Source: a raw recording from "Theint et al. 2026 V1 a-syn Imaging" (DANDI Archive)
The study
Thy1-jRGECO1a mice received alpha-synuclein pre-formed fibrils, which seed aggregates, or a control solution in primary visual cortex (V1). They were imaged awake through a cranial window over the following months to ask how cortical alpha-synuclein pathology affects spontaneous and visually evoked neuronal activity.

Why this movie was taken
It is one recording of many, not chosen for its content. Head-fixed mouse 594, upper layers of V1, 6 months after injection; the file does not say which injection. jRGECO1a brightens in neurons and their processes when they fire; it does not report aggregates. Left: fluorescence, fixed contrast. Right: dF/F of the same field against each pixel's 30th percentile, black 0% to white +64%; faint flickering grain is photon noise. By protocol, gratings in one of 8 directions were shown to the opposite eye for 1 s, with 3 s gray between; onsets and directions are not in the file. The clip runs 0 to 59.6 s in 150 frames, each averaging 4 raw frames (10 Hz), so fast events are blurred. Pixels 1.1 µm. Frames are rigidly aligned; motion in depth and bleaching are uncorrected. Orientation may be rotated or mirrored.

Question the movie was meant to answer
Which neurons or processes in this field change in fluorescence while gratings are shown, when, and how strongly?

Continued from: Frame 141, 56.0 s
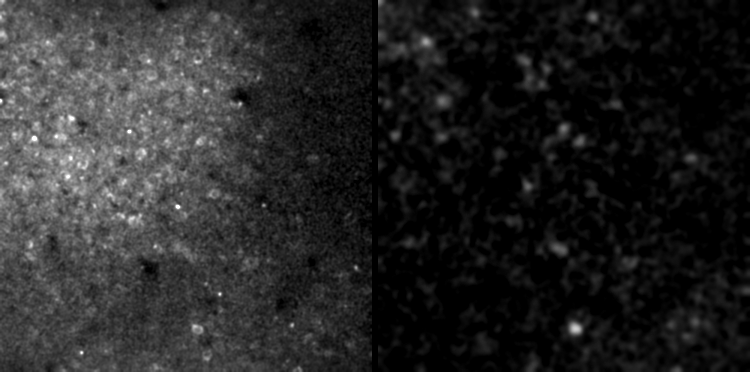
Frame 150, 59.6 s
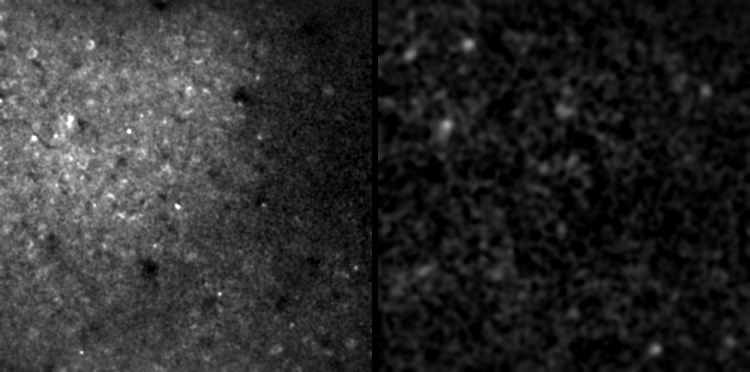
The network sinks to another deep lull, then recovers through brief responses in different neurons. The inner-edge neuron fires once more at 56.4 s, about 8 s after its 48.0 s burst, and at 56.8 s it is only modestly raised while the lower-field neuron is lost. Activity returns weakly at 57.2 s, including a lower-border ring. At 57.6 to 58.0 s an outer-flank neuron near the field's border stands at the top of the dF/F scale and a lower-flank soma is strong, with two weaker cells, probably through short bursts. By 58.4 s most have faded, the upper-border soma remains, and the ring-shaped central neuron is strong. It is lost by 59.2 s, when little stands out.

At 59.6 s a soma-sized spot with a short tail, perhaps a dendrite, brightens beside the dark gap used by the 14.0 s cell, about 13 µm from that cell's centre, so it may be a neighbour or a process of the same neuron. Two upper-flank rings and a lower-border soma join it. Diffuse signal is modest throughout the recovery, so the strongest cells are not simply shared glow.

Looking back over the minute, single-cell responses repeat best at 4.0 s, and the set of active cells recurs most strongly 32 s later. That is the imprint expected of 1 s gratings every 4 s in a repeating order of eight directions, so many of these responses are probably visual, though exact onsets stay unknown.

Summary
Excitatory neurons in this V1 patch turn synaptic input and spikes into calcium signals. jRGECO1a brightens as calcium enters and, in Thy1 mice, loses half its signal in under 0.2 s once firing stops [PMC6181368]. Throughout the movie small sets of neurons took short turns, about 4 of 136 responsive spots at a time, over a fluctuating diffuse signal that is probably neuropil. Some cells fired longer: a central neuron held a plateau from 6.0 to 7.6 s, and an outer-edge flank cell fired bouts separated by clearance between 14.4 and 22.0 s. Three separated neurons brightened together at 48.0 s and had largely faded by 48.8 s. A relay of brief responses at 52.0 to 56.0 s passed from the flank to a lower-field neuron.

Diffuse signal rose field-wide around 6.8, 14.0, 18.8, 23.6, 38.0, 51.6 and 54.8 s and fell to deep lows near 12.8, 16.0, 30.0, 36.0, 39.2, 44.8, 53.2 and 56.8 s. Inactive bright spots and the resting cell pattern stayed steady through these swings, so changes in input or arousal explain them better than depth shifts.

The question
Largely yes for which cells, when and how strongly; partly for gratings. Single-cell signals, with local background removed, repeat best at 4.0 s, the grating cycle, in both halves of the clip. The same holds in the four other grating recordings compared and not in one made before a black screen. So visual drive is probable for many cells, though onset times are unknown. The clearest example is the inner-edge flank neuron, firing from about 16.4, 20.4, 36.8, 40.4, 48.0 and 56.4 s. Others are the soma beside the lower dark gap at 38.0 and 50.0 s, the isolated ring cell at 0.4 and 14.4 s, and the lower-field neuron at 55.6 s. The strongest reached the top of the scale, +64% or more; most were weaker. Possible dendrites brightened at 38.0 and 50.8 s. The diffuse signal alone shows no secure 4 s rhythm here. Direction tuning, and any effect of alpha-synuclein, cannot be judged.

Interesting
1. The set of active cells recurs most strongly after 32.0 s, eight grating cycles. Two inner-flank neurons fired together at 22.8 to 23.2 s and again at 54.8 to 55.2 s, followed each time by the same lower-field neuron. The eight directions were probably shown in a fixed order, with each direction recruiting its own cells. I am fairly confident of the recurrence and less sure of its cause, since only one repeat fits in the clip. Aligning traces to the stimulus log would test it.

2. Diffuse signal often collapsed field-wide within 0.4 s. In other V1 recordings, neuropil follows gratings and is coherent over at least 200 µm [PMC5519560], so falling shared input could do this. Steady bright spots argue against brain movement, though a shift of a micron or two could escape notice. Pupil and running records, plus a calcium-independent marker, could separate arousal from stimulus.

3. Tiny bright spots persisted while barely changing in dF/F. They may be sensor in lysosomes, which is known for jRGECO1a, including these Thy1 lines [PMC4846379, PMC6181368], or lipofuscin. Their stability is clear, but their identity is a guess. Spectral imaging, then lysosomal and phospho-synuclein staining, could test it, including any link to pathology.

